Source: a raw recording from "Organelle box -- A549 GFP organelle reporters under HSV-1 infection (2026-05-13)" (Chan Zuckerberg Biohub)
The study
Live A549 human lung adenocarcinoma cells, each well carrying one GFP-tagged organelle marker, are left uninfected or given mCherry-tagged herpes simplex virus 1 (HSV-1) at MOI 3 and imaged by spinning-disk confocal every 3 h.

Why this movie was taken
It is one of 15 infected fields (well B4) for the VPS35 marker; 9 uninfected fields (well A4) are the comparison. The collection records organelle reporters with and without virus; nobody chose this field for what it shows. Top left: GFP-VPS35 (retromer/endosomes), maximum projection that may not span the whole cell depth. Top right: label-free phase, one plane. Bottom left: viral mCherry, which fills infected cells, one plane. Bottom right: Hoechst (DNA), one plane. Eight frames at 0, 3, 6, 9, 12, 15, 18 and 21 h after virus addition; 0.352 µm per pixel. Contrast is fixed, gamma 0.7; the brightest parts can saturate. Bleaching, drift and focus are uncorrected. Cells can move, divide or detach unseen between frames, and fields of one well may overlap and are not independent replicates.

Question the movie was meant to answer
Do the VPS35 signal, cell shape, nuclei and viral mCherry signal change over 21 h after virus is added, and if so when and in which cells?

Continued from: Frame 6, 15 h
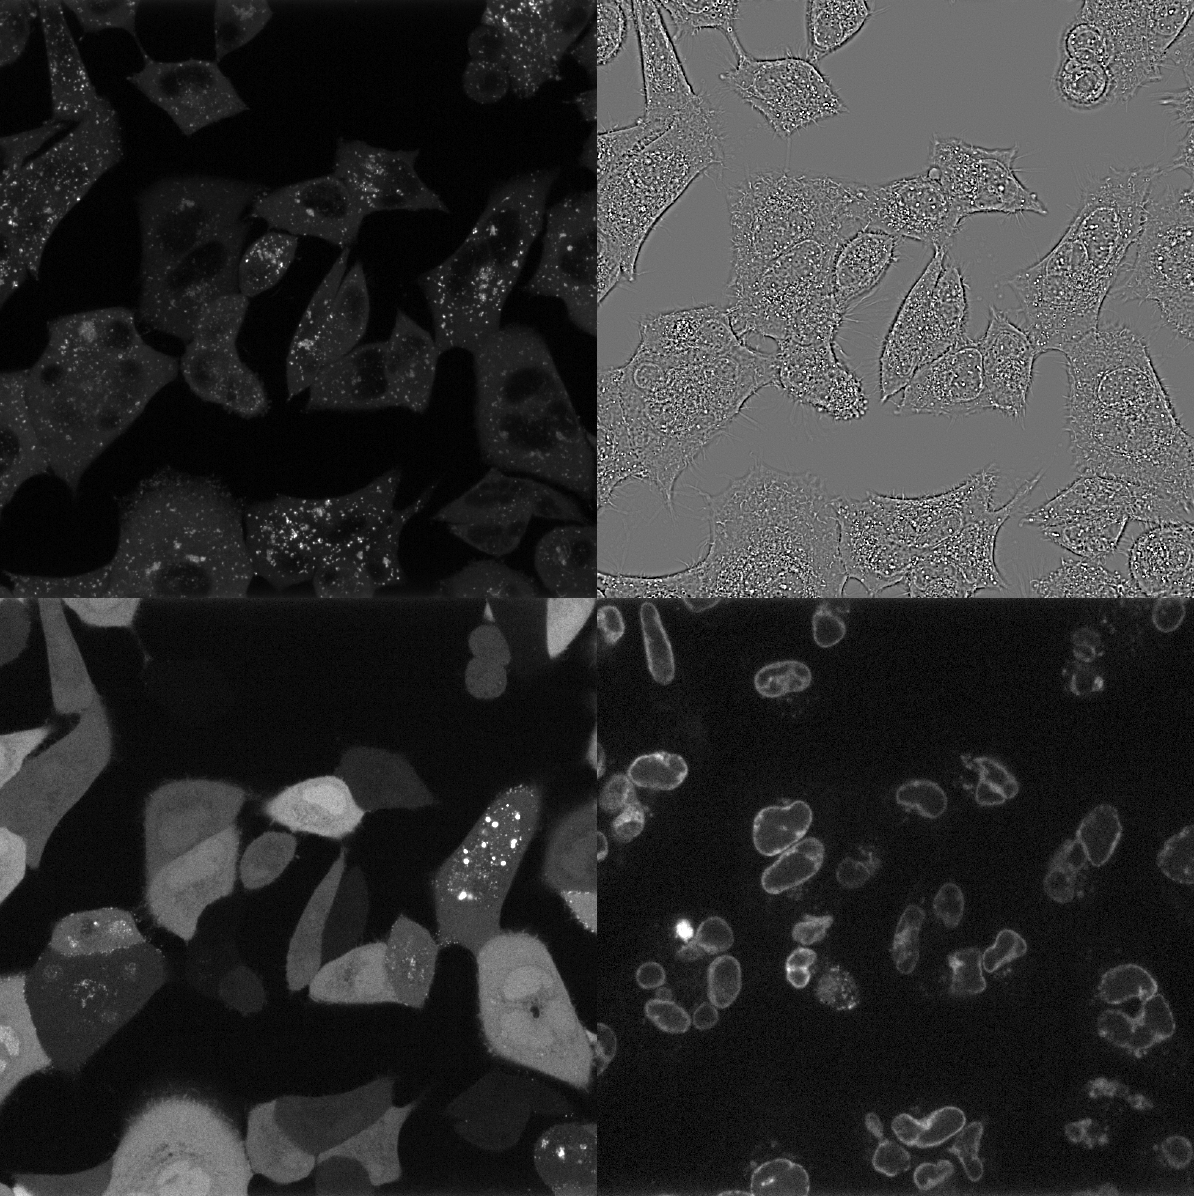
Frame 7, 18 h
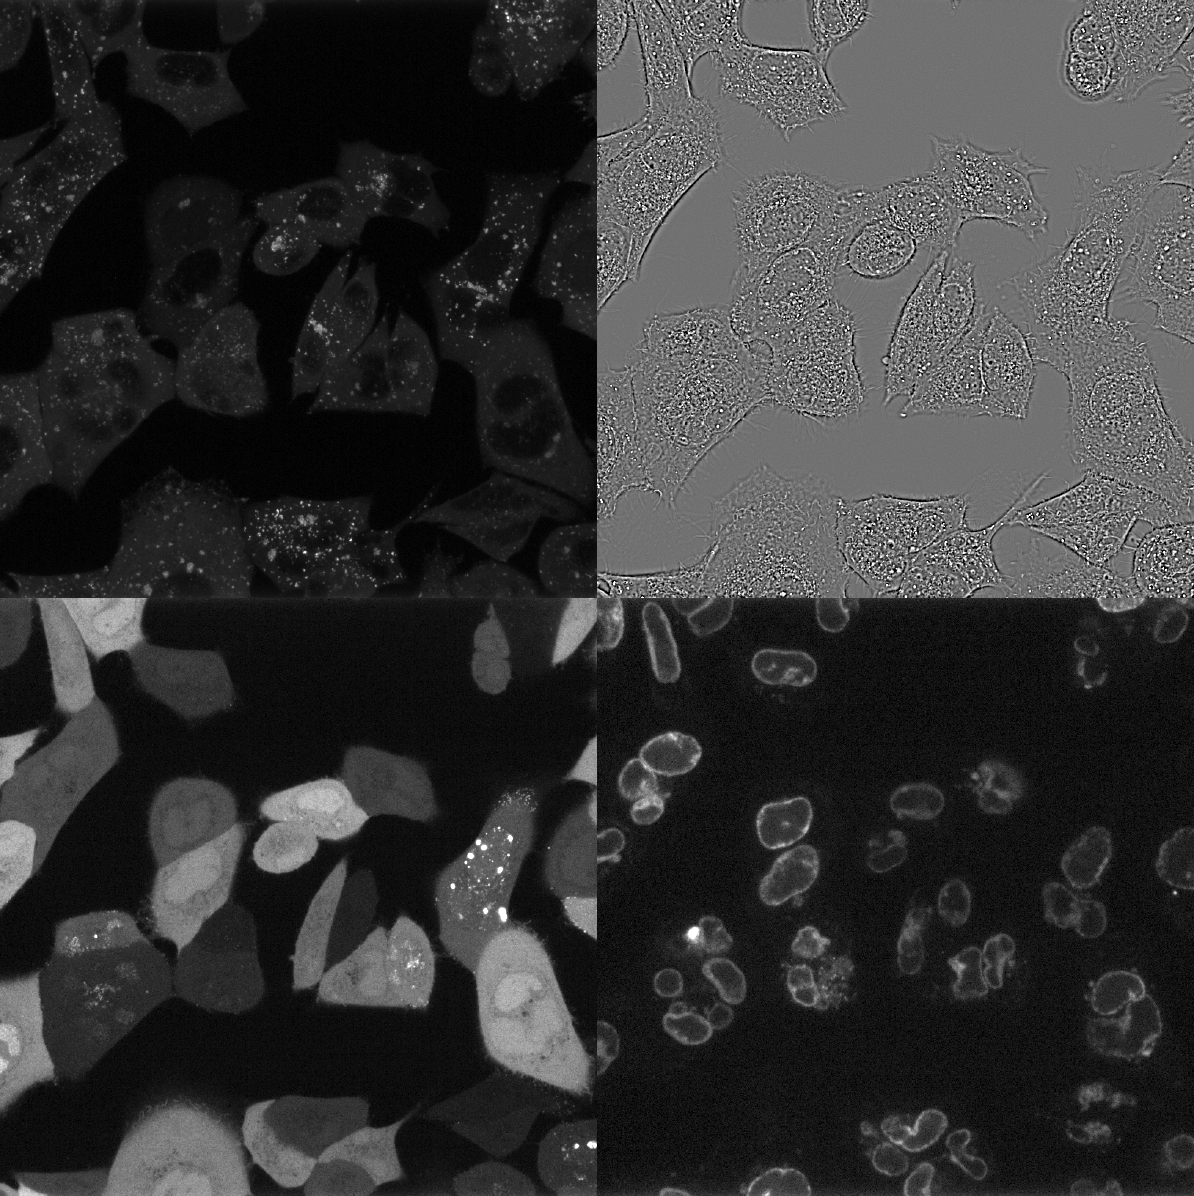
The lagging cells are catching up while the early ones deepen their infection, so the sheet is converging without yet being uniform: essentially every cell in view is now above mCherry background. The upper cell, whose nucleus hollowed before its reporter rose, now has clear mCherry and a smoother Hoechst rim, supporting nuclear remodelling ahead of detectable reporter. The small oval cell in the island has more than doubled its mCherry and rounded up, whereas the broad multinucleate cell and one spindle-shaped neighbour stay dim.

In several strong expressers the nucleus stands out more sharply from the cytoplasm in mCherry, consistent with reporter in enlarged, organelle-poor nuclei, although the focal plane may contribute.

Most cells remain attached, and the two dim central cells have spread into a broader, smoother outline. The paired bodies still have not flattened, though their mCherry keeps rising. In the speckled cell, globules persist and fine specks gather at one tip; the globules do not coincide with VPS35 clusters, so they are probably not retromer-bearing endosomes.

VPS35 clusters beside the nucleus in the oval, speckled, spindle-shaped and top island cells. Across the sheet its fine puncta have fallen to about 40% of their starting density, against over three quarters kept in uninfected fields. Retromer therefore seems to be leaving dispersed endosomes, or the endosomes are regrouping, while some membrane-bound signal persists in every region.

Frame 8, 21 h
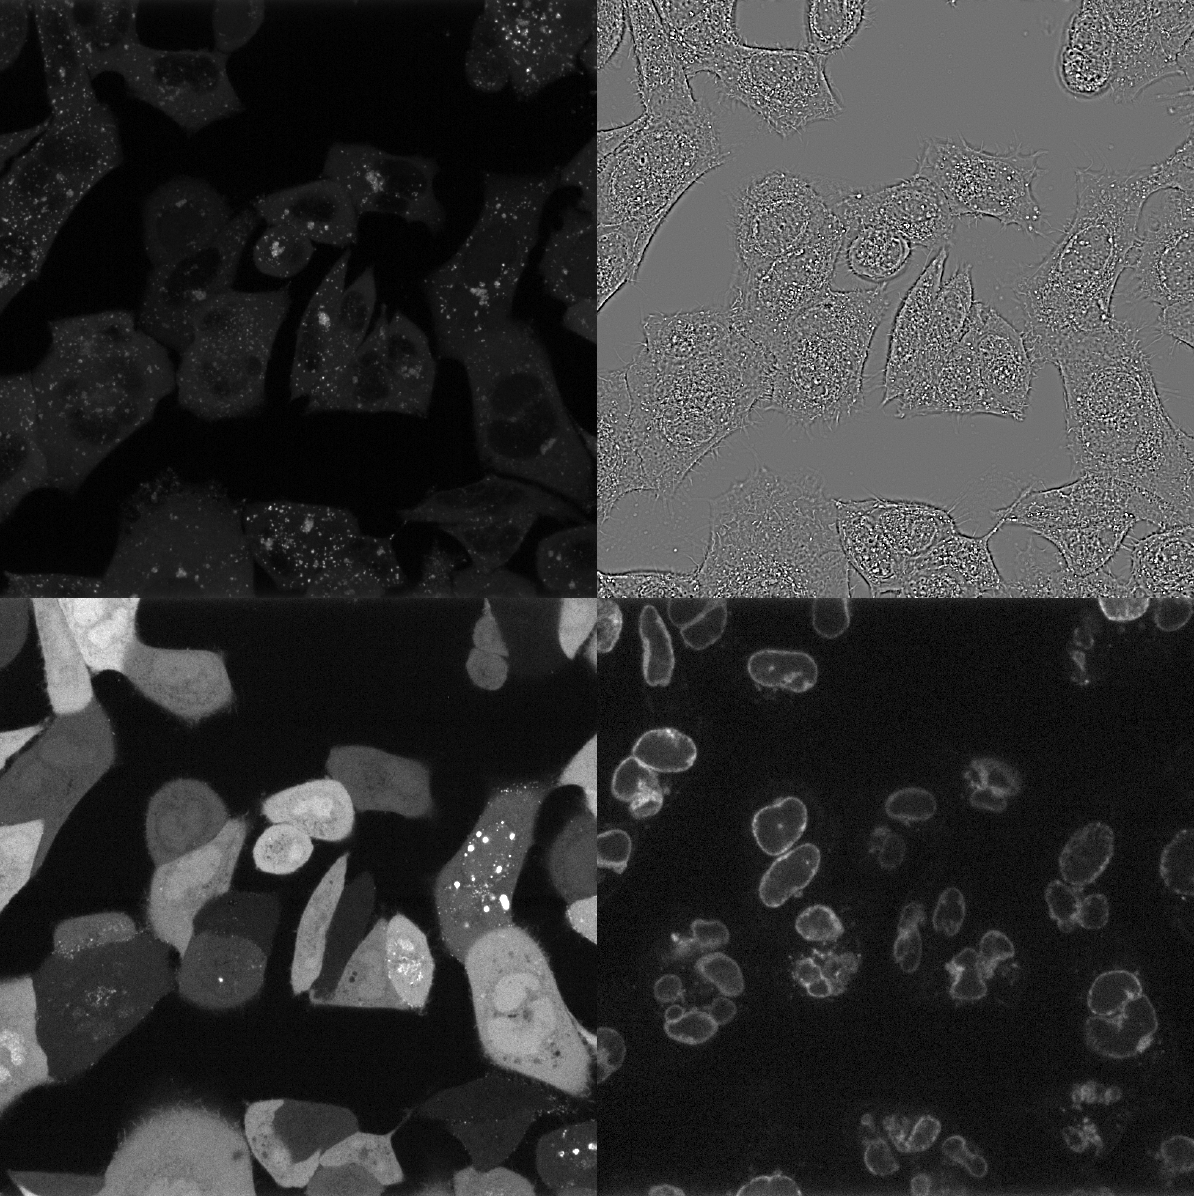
Late infection is deepening cell by cell without collapse of the sheet. mCherry has risen again in the upper cell, whose nucleus hollowed before its reporter appeared, and in the oval island cell, which is rounder. The gap between the two dim central cells has widened: one has risen further while its neighbour barely changed. Even the dimmest cells are now several times above background, so cells differ in level and timing rather than in whether they are infected.

Small dark, mCherry-excluding spots are more evident in the large lower-right cell and a bright island cell, probably vacuoles or swollen organelles. Most nuclei keep Hoechst rims around dark interiors. Most cells remain attached, so widespread lysis is not visible; the paired bodies are still rounded, with small ring-like Hoechst outlines and slightly more mCherry.

VPS35 puncta are down to about a third of their starting density, and the diffuse pool has fallen by nearly half. In the large mCherry-positive cell at the lower edge only a few coarse spots remain, while other cells keep juxtanuclear clusters. Uninfected fields imaged the same way keep three quarters or more of their puncta and about three quarters of the diffuse signal, so bleaching can explain only part of this. Loss of GFP-VPS35 through viral host shutoff, which strips host mRNA in other cells (PMC7925104), and release of retromer from endosomes are both possible.

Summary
Retromer cycles between the cytosol and endosomes, so healthy A549 cells show VPS35 puncta over a diffuse pool. HSV-1 then imposes a nuclear programme on this system, out of step from cell to cell. At 0–3 h cells spread, move and complete a division without detectable mCherry. By 6 h a few express it faintly, while many more have retracted and blebbed; cell cover falls from 74% of the field at 3 h to 47% at 9 h. By 9–12 h expression is widespread and Hoechst retreats to rims and strands, probably because viral replication compartments displace host chromatin, as seen at similar times in other cells (PMC6832731). Late cells follow: the upper cell keeps filled chromatin at 12 h, hollows at 15 h and is clearly mCherry-positive by 18–21 h. Several retracted cells respread between 12 and 21 h, so contraction was not simply early death. VPS35 puncta thin out from about 6 h, to half their starting density at 9–12 h and a third at 21 h, and the remainder gathers into coarse juxtanuclear clusters in some cells. At 21 h most cells remain attached, mCherry stands out in many nuclei, and dark vacuole-like spots mark some strong expressers.

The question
The movie answers largely yes when set beside three uninfected fields. mCherry changes: absent at 0–3 h, faint in a few cells at 6 h, in about two thirds of the cell area at 9 h and in essentially every cell by 18 h, still uneven at 21 h; uninfected fields never show it. Nuclei change in most cells, from filled to rimmed at 9–12 h and later in lagging cells; uninfected nuclei stay filled. Shape changes by 6 h, mostly before detectable mCherry, and partly reverses by 15–21 h; uninfected sheets only spread and keep dividing, whereas no condensed mitotic chromosomes appear here after 0 h. VPS35 falls from about 51 to 16 puncta per 1000 µm², and the diffuse pool by nearly half; uninfected fields keep at least three quarters of their puncta and about three quarters of the diffuse signal. Bleaching therefore explains part, not all. The loss is sheet-wide and not clearly greater in strong expressers. A second infected field of the same well shows the same changes. One infected and one uninfected well are compared, so well or inoculum effects are not excluded.

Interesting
1. Nuclear hollowing can precede strong mCherry, as in the upper cell, and the broad multinucleate cell stays dim despite rimmed nuclei. The reporter may lag replication, or be diluted in a large cell. Confidence is fairly high for the order, low for the cause. ICP8 labelling with faster imaging, plus a viral polymerase inhibitor, would test it.

2. Cells contract by about 6 h and several later respread, while uninfected sheets never contract. This could be an early viral effect on actin and adhesion that cells overcome, or a response to the inoculum. The reversal is clear; the cause is not. Mock-treated and UV-inactivated virus controls with an actin reporter would separate these.

3. VPS35 puncta decline early and even in mCherry-low cells. Host shutoff may deplete the reporter, or infection may release retromer from endosomes; since VPS35 overexpression lowered HSV-1 yield in other work (PMC8066283), losing retromer could favour the virus, but that is a guess. Confidence is high for the loss, low for the cause. Endogenous VPS35 blots, EEA1 and LAMP1 staining, and a shutoff-deficient virus would separate these. The mCherry globules that persist in one cell do not coincide with VPS35 clusters, so they are probably a separate phenomenon.

